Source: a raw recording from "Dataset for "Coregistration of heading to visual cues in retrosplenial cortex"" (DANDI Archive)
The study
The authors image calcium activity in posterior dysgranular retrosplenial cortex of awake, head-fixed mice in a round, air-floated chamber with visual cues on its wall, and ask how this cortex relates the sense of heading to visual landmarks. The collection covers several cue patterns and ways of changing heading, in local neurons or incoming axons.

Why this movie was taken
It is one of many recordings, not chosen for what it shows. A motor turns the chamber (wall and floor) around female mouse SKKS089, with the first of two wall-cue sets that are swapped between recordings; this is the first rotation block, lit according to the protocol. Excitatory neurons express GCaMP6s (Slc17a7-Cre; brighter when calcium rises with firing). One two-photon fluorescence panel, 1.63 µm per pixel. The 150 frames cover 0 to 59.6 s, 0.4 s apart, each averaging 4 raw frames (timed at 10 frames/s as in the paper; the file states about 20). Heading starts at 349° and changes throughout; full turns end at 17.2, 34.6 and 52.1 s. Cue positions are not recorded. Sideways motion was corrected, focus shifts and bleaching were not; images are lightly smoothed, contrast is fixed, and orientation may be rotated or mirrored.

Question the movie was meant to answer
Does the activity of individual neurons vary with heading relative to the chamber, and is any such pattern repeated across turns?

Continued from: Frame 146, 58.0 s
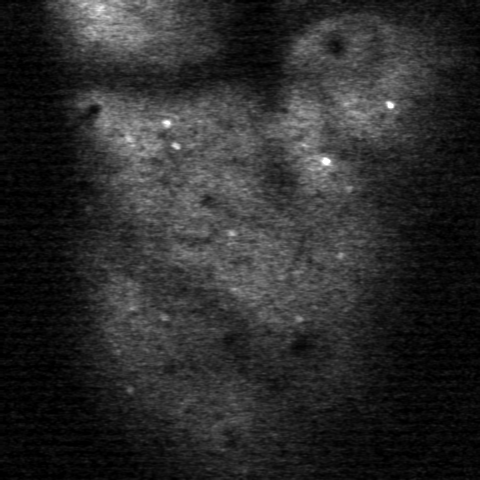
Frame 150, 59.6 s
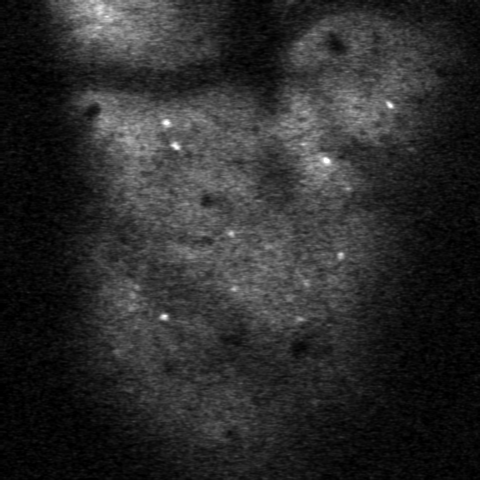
In the lower-left tissue, one neuron probably fires a burst: it is faint at 58.0 and 58.4 s, abruptly bright at 58.8 s, and still bright at 59.6 s, as rapid calcium entry followed by slow GCaMP6s decay would give. Below the upper-left vessel, the lower companion also strengthens at 58.8 s and dims somewhat by 59.6 s. The neuropil rises with them by almost a tenth, so the two may share a drive, while the mid-field gap and the tissue texture stay the same.

Other cells change later or in the opposite direction. The right mid-field cell and a lower mid-field cell gain calcium toward 59.6 s, while the outer right-hand cell dims.

These onsets fall about 140° past the start, but the lower-left neuron was silent at the equivalent headings near 6.7, 24 and 41 s. Over the whole block, neurons clearly vary their activity, far fewer are bright at the end than in the first seconds, and only a few loosely repeat with heading.

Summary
Excitatory retrosplenial neurons fire in scattered, partly overlapping episodes as the wall cues sweep past. Spiking lets calcium in, GCaMP6s brightens, and the signal decays slowly as calcium is cleared, blurring the heading at which each cell fired. In other work, this cortex combines visual landmarks with head-direction signals.

- First turn: many cells and the neuropil brighten in the first 2 s. The curved chain's upper cell is active near 2 to 6, 8 to 11 and 13 to 17 s. Two neurons below the upper-left vessel rise near 12 s.
- Second turn: lower mid-field cells fire in sequence from 22 to 25 s. The upper-left pair returns near 29 to 30 s and the chain from 30.4 s. Two long-silent neurons switch on near 34 s.
- Later: a right-hand vessel cell bursts at 42.8 s, a late-recruited upper-left cell from 48.4 s, the chain at 50 to 52 s and a lower-left cell at 58.8 s.

Many joint changes follow field-wide rises and falls of the neuropil, so shared drive probably adds to them. Clear image blur is limited to moments such as 46.4 and 50.8 s.

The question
Partly. Individual activity clearly varies during rotation, but that alone does not show heading coding: in another recording from this mouse, cells varied about as much during 30 s at a fixed heading. Of 128 cells that varied, 13 to 16 repeated across three turns better than a 5% chance level, against about 6 expected, so the excess is modest.

The best candidates are imperfect. A cell near the right-hand vessel is weak at 8.8 s, clearer at 25.6 s and strong at 42.8 s, always near the same heading. The lower neighbour below the upper-left vessel rises at 12.4, 29.6 to 30.4 and 46.8 s, amid other episodes and shared rises. The upper chain cell is active late in each turn, but its third burst starts about 40° late. A cell beyond the right-hand vessel peaks near 9 and 25.6 s and then stays silent. The mid-field band cell that peaks at 8.8 s has no later repeat.

Three full turns, slow GCaMP6s and field-wide fluctuations prevent a firmer answer.

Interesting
1. The active set shrinks and changes across turns. About 20 of the 128 cells are bright at any moment in the first turn, 12 in the second and 9 in the third. Thirty cells are bright only in the first turn and ten only in the third. Falling arousal, adaptation to the cues or slow depth drift could explain this. I am confident in the change, not its cause. Repeated blocks with pupil tracking and a static red marker for depth would help.

2. Some cells stay bright across many headings. The outer right-hand, right-hand vessel and upper-left cells often reach the display ceiling, which hides their peaks, yet each also dims markedly at times. They may fire tonically or track behavioural state. My confidence is moderate. Unclipped data, with stationary and dark recordings, could separate these.

3. Cells and neuropil rise and fall together. Near 29, 38 and 54 to 59 s the whole field dims and recovers within a few seconds or less, while tissue texture stays steady. Arousal or small body movements are likely causes, though an optical cause is not excluded. My confidence is moderate. Recording pupil, whisking and running, and removing the shared signal before testing tuning, would show what is left for heading.

